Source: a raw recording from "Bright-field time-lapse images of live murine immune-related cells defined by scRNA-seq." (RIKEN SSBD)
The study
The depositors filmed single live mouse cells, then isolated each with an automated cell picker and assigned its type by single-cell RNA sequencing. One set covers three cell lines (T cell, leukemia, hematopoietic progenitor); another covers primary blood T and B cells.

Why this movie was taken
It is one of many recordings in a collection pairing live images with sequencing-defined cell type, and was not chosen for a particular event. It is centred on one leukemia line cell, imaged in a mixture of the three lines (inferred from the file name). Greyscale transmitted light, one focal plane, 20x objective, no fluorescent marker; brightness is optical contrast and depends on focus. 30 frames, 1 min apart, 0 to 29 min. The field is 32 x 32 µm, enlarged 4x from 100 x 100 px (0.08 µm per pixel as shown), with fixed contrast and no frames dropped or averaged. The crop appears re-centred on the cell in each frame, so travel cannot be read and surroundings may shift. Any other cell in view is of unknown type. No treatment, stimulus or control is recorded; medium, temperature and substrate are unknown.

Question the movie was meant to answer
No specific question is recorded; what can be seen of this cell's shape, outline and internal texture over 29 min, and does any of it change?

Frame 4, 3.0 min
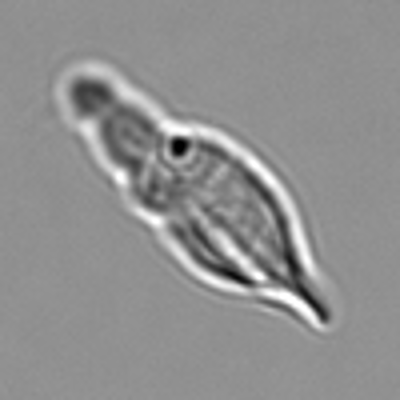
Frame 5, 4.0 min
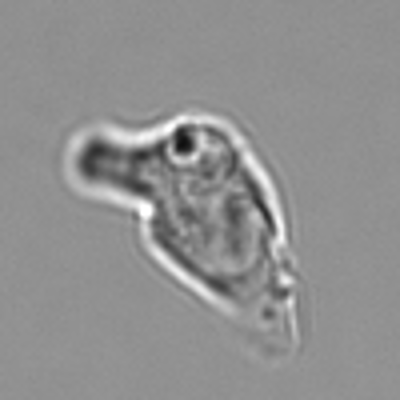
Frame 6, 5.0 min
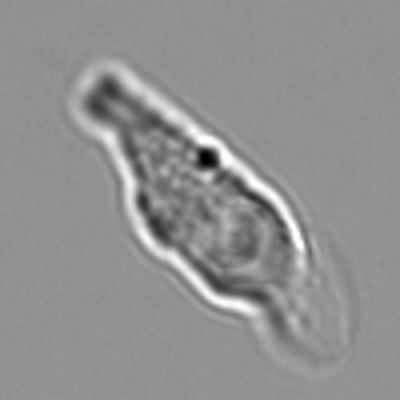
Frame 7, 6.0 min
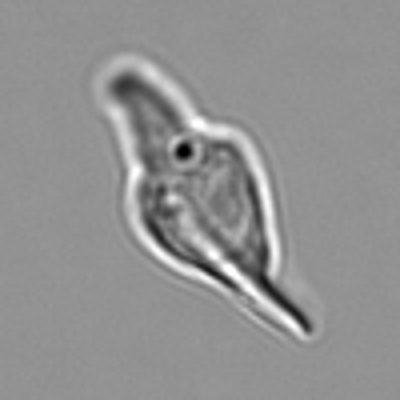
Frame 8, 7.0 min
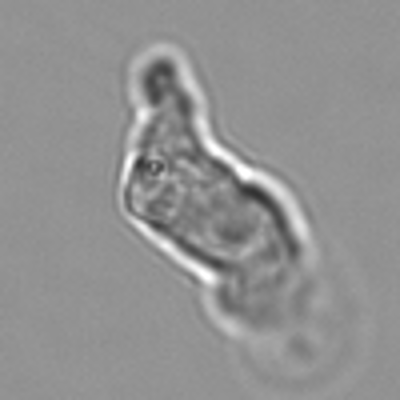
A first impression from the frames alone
The front switches between flat sheet and ridged blade on almost every frame, in two separate bouts. Frames show blade at 3 min, lobe at 4, sheet at 5, blade at 6, fan at 7, blade at 8, and again blade at 21, sheet at 22, twisted blade at 23, sheet at 24. Each change takes no more than one frame interval, and the ridge inside the body comes and goes with the blade. The notes call the changes non-periodic overall, but within each bout the front flips nearly every minute. Inference: the true flip may be faster than the sampling and aliased, for example a free-standing or weakly attached sheet that flicks, folds or turns edge-on as one piece. Actin assembly and disassembly on each cycle is the alternative. Free-standing sheets are known in neutrophil-like cells, but repeated flipping of one sheet is not established here.

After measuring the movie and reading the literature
Crawling leukemia cell's front changes shape every minute
In one crawling leukemia cell the front is at some minutes a wide, faint sheet and at others a narrow, dark blade, but no regular flipping was detected and the cause is untested; short-lived sheets rebuilt between pictures are the simplest account, with the cell rolling over as a possible contributor.

What decides the claim cannot be tested here: there is no fast imaging, depth, membrane or actin marker, or reflection contrast. What follows is about one cell.

The cell is polarised, with a thick rear knob, trailing fibres and a restless front. Two front forms are real: blade fronts (5 frames) are narrower than sheet fronts (9 frames; 7.3 vs 11.4 µm), darker and more contrasted, with a stronger internal line, and the cell is equally long (26.4 vs 27.0 µm). Background noise is steady and no frame is duplicated. Of 11 neighbouring pairs of classified frames, 7 change form and 4 do not.

The claimed order is weaker. Front width, contrast, ridge and area show no significant alternation over the movie or in either bout; the nearest is p=0.07 in eight frames picked because they seemed to alternate. With 30 frames, this is lack of evidence, not proof of randomness.

The best account is ordinary: thin leukocyte-type lamellae, built and collapsed at varying tilts. In HL-60 cells, sheets and rosettes live about 60 s and mostly collapse to linear structures (PMC5614560), so one frame per minute would show a largely new front. A front with more than one element is seen in frames 10, 15 and 23. Only one of six blade frames, frame 10, clearly shows a flat sheet beside the blade; in 7, 9 and 22 a faint patch is not distinguished from halo by profile.

One result goes against this account. Around frames 7-9 (blade, fan, blade), a granule crosses the cell axis and back, about 4 then 7 µm, and changes focus, as a rolling cell would give. Granule jumps correlate with contrast jumps (0.45, p=0.014), but this rests partly on frame 8 (0.33, p=0.09 without it), and in five of seven changes the granule moved only 0.6-2.0 µm. Rolling may contribute to some changes; it is not shown as the general cause. A single sheet turning or folding as one piece also remains possible, since Rac1-driven ruffles can unfurl with rotation (PMC8042924).

Projection matters: a single plane makes a tilted sheet look like a blade, and minute sampling hides intermediates. Frames were not averaged or dropped, and enlargement cannot create the two forms. Re-centring removes travel.

None of five other movies shows the change, including three other leukemia cells, so this is not shown to be typical of the line. The record does not mention it, and no paper was found.

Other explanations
(a) One sheet flicks, folds or turns edge-on as one piece, aliased: about 0.12. For: length is the same in both forms (26.4 vs 27.0 µm); Rac1-driven ruffles can collapse and unfurl with rotation (PMC8042924). Against: frames 10, 15 and 23 have two elements; no significant alternation; equal length also fits rebuilding. A single partly folded sheet could give frame 10.
(b) The cell rolls about its long axis and shows the same front face-on or edge-on: about 0.18, raised after the check. For: the granule goes from -1.0 to about +3.5 to -3.1 µm across the axis, with changed focus, in frames 7-8-9; it is on the other side and bright in sheet frames 1-2. Jumps in granule position correlate with jumps in front contrast (Spearman 0.45, p=0.014). Against: without frame 8 this is 0.33 (p=0.09), and also without frames 1-4 it is 0.25 (p=0.24); front width does not follow (0.18, p=0.35); granule side does not differ between blade and sheet frames (p=0.71); in the other 5 of 7 changes the granule moves only 0.6-2.0 µm. The granule could also move inside the cell.
(c) Sheet lifts and folds back after failed adhesion (classical ruffle): not separable here, overlaps the best explanation and (a).
(d) Focus alone: about 0.03; width and geometry change too, with sharp and faint parts together. Focus may exaggerate contrast.

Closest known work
Nearest: PMC5614560 (opened): HL-60 pseudopods are thin free-standing sheets and rosettes of interleaved sheets, lifetime about 60 s, most collapsing to linear structures; similar planar protrusions in fixed Jurkat cells. Same: thin sheets, several at once, linear collapse, timescale. Differs: human cells, 3D fluorescence. Left as new: only a bright-field, once-a-minute example in one mouse leukemia cell. PMC8042924 (opened): optogenetic Rac1 ruffles in RPE1 cells collapse to folds and unfurl with rotation on reactivation; differs in cell type and drive. PMC7725310 (opened): random pseudopod starts and growth over seconds, including neutrophils; no sheet orientation. PMC9763939 (not opened; abstract): amoeboid migration of B-cell leukemic lines; no sheet flipping in the abstract.

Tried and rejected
My first draft said the blade and sheet coexist in frames 7, 9, 10 and 22: the profile test did not tell 7, 9 and 22 from frame 4, so only 10 is kept as clear. It also dismissed rolling on frames 9-14: measuring all frames showed a side change at 7-9, so rolling was raised. The automatic granule pick in frame 8 landed on the outline (+4.5); the ring itself gives +3.5 µm. Area conservation is not testable in projection. Thick/thin segmentation failed inside the body in sheet frames. The automatic tip was poor in frames 15, 19 and 30. No periodicity detected. The gain 2.5 view clipped faint sheets, redone in a check.

